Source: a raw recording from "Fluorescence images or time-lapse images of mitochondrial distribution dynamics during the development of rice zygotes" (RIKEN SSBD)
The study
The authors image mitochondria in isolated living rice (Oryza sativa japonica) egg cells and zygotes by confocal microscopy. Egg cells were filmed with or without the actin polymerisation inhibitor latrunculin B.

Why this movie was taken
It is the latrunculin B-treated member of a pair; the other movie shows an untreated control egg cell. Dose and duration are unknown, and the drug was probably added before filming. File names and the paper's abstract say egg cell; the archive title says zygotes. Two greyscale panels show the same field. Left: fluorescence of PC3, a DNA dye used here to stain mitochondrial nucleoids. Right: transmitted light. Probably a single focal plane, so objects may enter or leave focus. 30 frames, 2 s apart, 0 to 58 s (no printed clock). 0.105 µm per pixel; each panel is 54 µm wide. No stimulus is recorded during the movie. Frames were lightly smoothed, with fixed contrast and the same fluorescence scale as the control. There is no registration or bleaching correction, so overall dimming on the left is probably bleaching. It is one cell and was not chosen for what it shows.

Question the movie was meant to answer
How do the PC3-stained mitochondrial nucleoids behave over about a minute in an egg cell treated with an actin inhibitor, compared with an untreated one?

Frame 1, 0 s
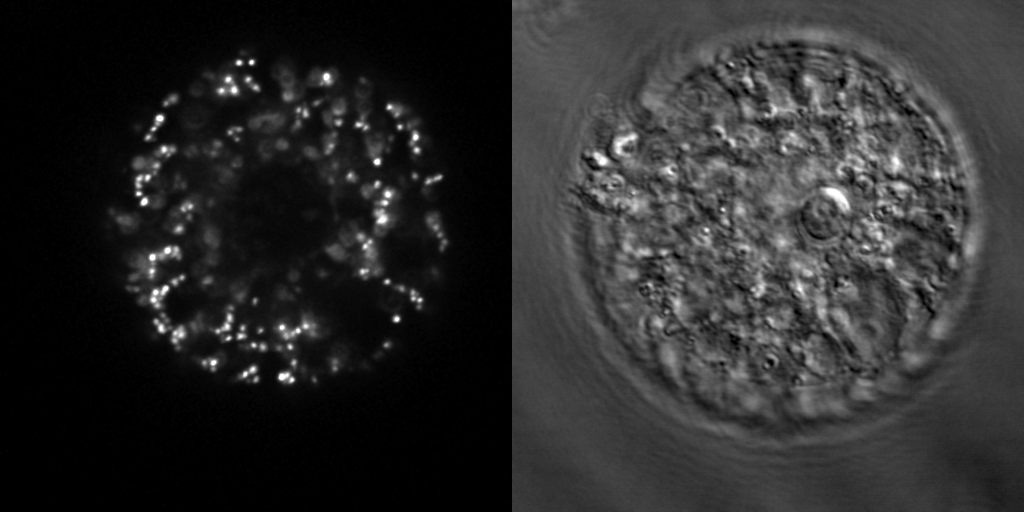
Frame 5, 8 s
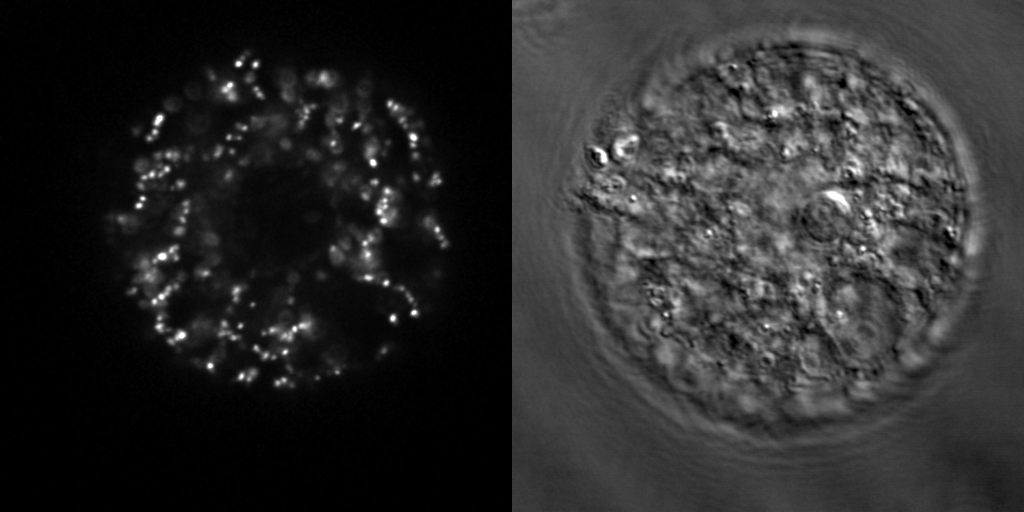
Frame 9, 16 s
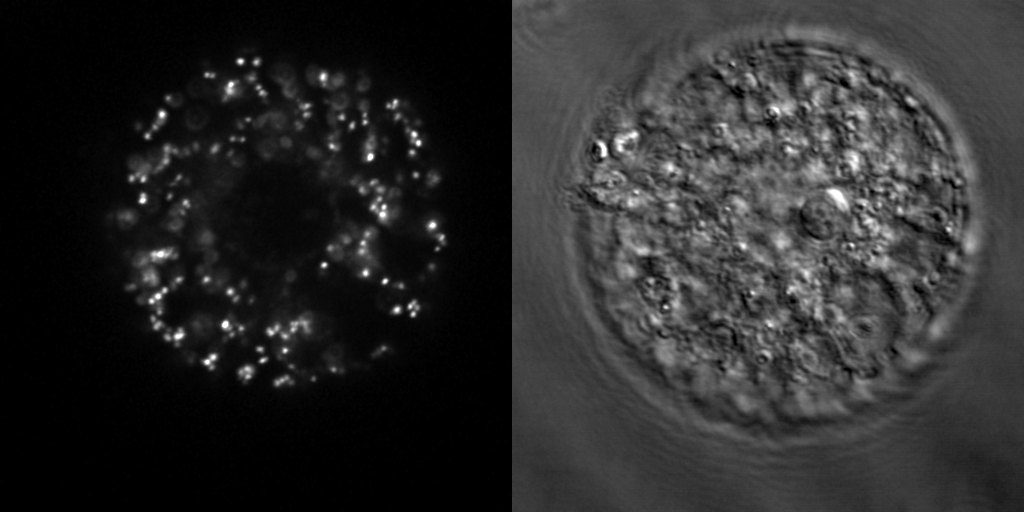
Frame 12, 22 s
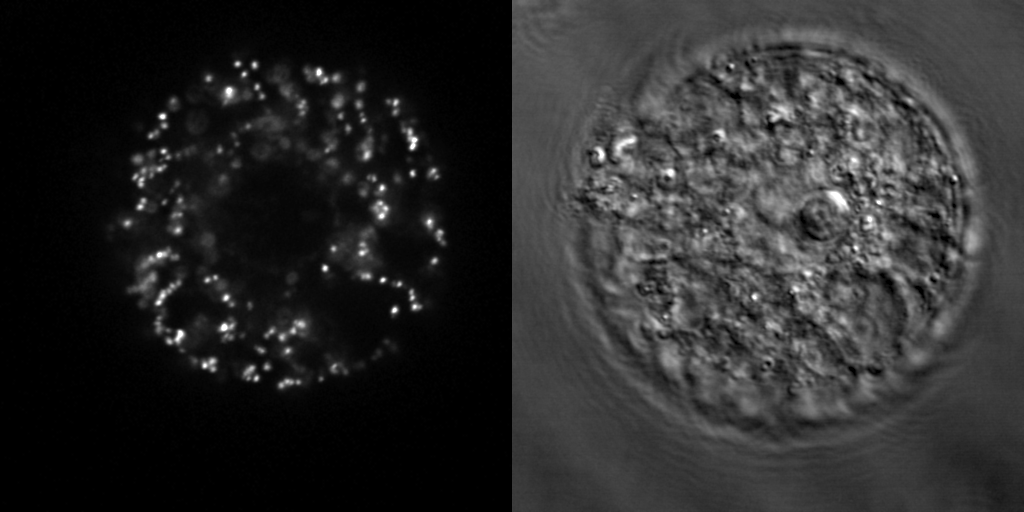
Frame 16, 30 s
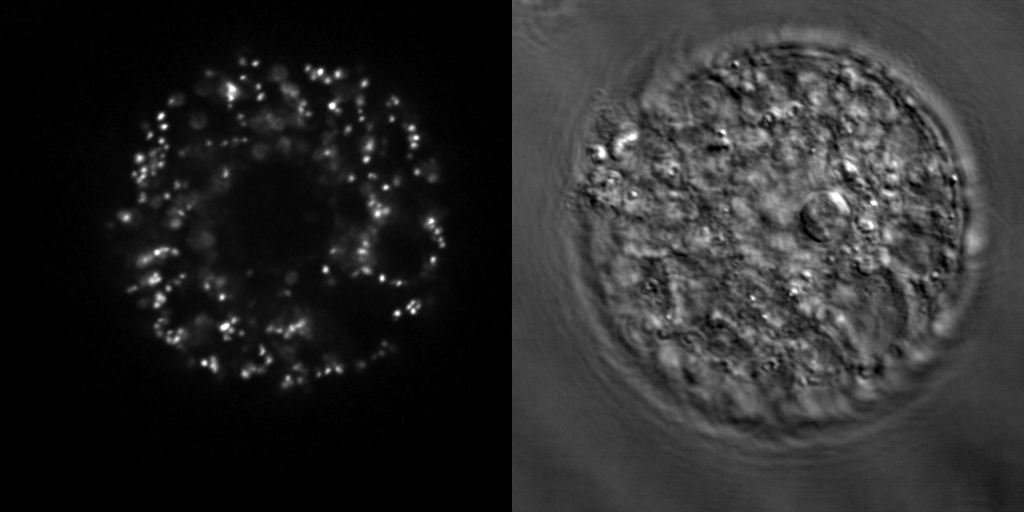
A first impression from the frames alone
Dim, larger bodies line the nucleus while bright nucleoids lie farther out. Seen in frames: dim round bodies of roughly 1.5-2 µm line much of the nuclear margin throughout, including a row capping one side (clear at 32-38 and 48 s) and a nearly stationary one in the thin cytoplasm between nucleus and large vacuole. Most sharp bright nucleoids lie outside this shell. Established knowledge: plastids carry DNA and often gather around plant nuclei. Inference: if these are plastids, the two organelle populations are sorted here. Loss of actin would then have released mitochondria from the nucleus, but not plastids. Mitochondria above or below the focal plane could also look like dim discs, and a curved nucleus would favour that.

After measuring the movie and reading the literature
Dim bodies line nucleus; their identity is open
In one drug-treated rice egg cell, dim round bodies line the nucleus while sharp DNA spots lie farther out, but the movie cannot tell whether most of these bodies are a second organelle or out-of-focus DNA spots.

Two tests decide what the dim bodies are, a focus series and a plastid marker, and neither can be run here. The one substitute, asking whether bodies narrow as they brighten, proved unreliable beside the nucleus: planted discs of constant size pass it in 46% of runs. Their identity therefore stays open.

The layout itself is real in this one latrunculin B-treated egg cell. Sharp mitochondrial nucleoids are sparse within 3 µm of the nucleus (0.01-0.04 per µm²) and common beyond 4 µm (0.13-0.17), while dim bodies peak 1-2 µm out. Masking by bright spots exaggerates the contrast, but a 3-13 fold excess remains after planted-disc correction. It rests on 7 perinuclear tracks.

In the outer cytoplasm, dim bodies behave like nucleoids leaving focus: 9 of 9 tracks beyond 5 µm narrow as they brighten, 6 significantly, against 21% expected for constant discs. The most isolated one turns from lopsided rings into a compact spot and back. Ring-like bodies also occur in the control.

At the nucleus the evidence is divided. Only 2 of 7 tracks couple size and brightness significantly, which constant discs would also give. For 2 of 7, a sharp nucleoid lies at the body's place in a missing or adjacent frame (3 of 18 frames; 0.04 at rotated positions), and a third shrinks to a 0.5 µm spot in frames 23-25; passing neighbours could mimic all three. One of the 7, between nucleus and vacuole, keeps 1.26 µm (CV 0.03) and travels with a refractile granule. It is probably a distinct body; plastid fits but is untested. My reading is that defocused nucleoids make up most of the shell with about 50% probability, a distinct organelle 25%, a mixture 25%.

A single optical plane could produce dim discs from nucleoids above or below it. Smoothing of 0.7 pixel and the display scale could not create 1-µm discs (inference); no projection or averaging is recorded for the movie.

Seen: the layout, and the lower nucleoid density at the nucleus than in the control (0.33-0.47 per µm² there). Untested: that actin loss caused it, and that plastids stayed behind. It is one cell per condition, and a dim shell in the control would be invisible (3-6% recovery). The nearest paper opened, PMC7076399, shows latrunculin B blocking chloroplast gathering at the nucleus in protoplasts, which does not favour retained plastids. The source paper was not found.

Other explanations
1. A perinuclear layer of plastids or another distinct organelle (about 25% for most of the shell). For: corrected excess at 1-2 µm; weak size-brightness coupling in 5 of 7 perinuclear tracks; one constant-size disc with a refractile partner; N-aryl-PC dyes can label chloroplast DNA (PMC8113587). Against: sharp spots at the place of 2 of 7 tracks and in a third; the other perinuclear bodies show little extra transmitted-light contrast (62.6 v 55.8 at rotated positions, no significance test); no marker.
2. A true mixture of distinct bodies and defocused nucleoids (about 25%). Fits the uneven behaviour of the 7 tracks best, but cannot be apportioned.
3. Masking by bright nucleoids: explains part of the contrast; the excess survives planted-disc correction.
4. Non-specific dye in granules or enlarged mitochondria: not excluded for the vacuole-side body. Refractile granules near the nucleus carry only slightly more intermediate PC3 signal than matched positions (0.36 v 0.31); farther out 0.43 v 0.33 and 0.41 v 0.22.
5. 'Actin loss released mitochondria but not plastids': cause untested. One cell per condition, no before/after, plastids not identified, control shell not visible.

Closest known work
Nearest: PMC7076399 (opened). Chloroplasts gather around the nucleus in cultured Arabidopsis protoplasts through actin; 1 µM latrunculin B inhibits it. Same: plastid-nucleus positioning and the same drug. Differs: somatic cells, days, arrival rather than retention. It does not favour plastids staying put. Left as new if real: non-mitochondrial bodies at the nucleus of an actin-inhibited rice egg cell; this is not established here.
PMC8113587 (opened): N-aryl-PC dyes stain nuclear and mitochondrial DNA, and PC1 chloroplast DNA in Arabidopsis stomata. No egg cells.
PMC5815851 (opened): actin anchoring and microtubules in perinuclear chloroplast movement in N. benthamiana leaf during immunity.
PMC10095797 (opened): latrunculin B turns mitochondrial filaments of Arabidopsis zygotes into clustered dots. No plastids or nucleoids.
PMC3723872 (opened): rice egg proteomics; includes chloroplast-precursor proteins, no imaging.
PMC13108849 (opened): organelle segregation review; nothing matching in the passages read.

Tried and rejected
First conclusion that the shell is mostly defocus was withdrawn as too strong: the size-brightness test has a 46% false-positive rate near the nucleus. My track linking also drops a body when it becomes compact or bright, which hides sharpening; a check looked for this. Automatic nuclear outline failed at the nucleolus, replaced by hand-placed circles. First tracking jumped to neighbours, replaced by soft-disc fits, which fail on faint rings. Refractile granules to PC3 were only weakly associated near the nucleus. Transmitted-light contrast for the vacuole-side body (136 v 50) is partly circular, as the offset was taken from it; its co-movement (r 0.88, 0.72) was not detrended, so shared drift could contribute. A check was refused (no searches left).

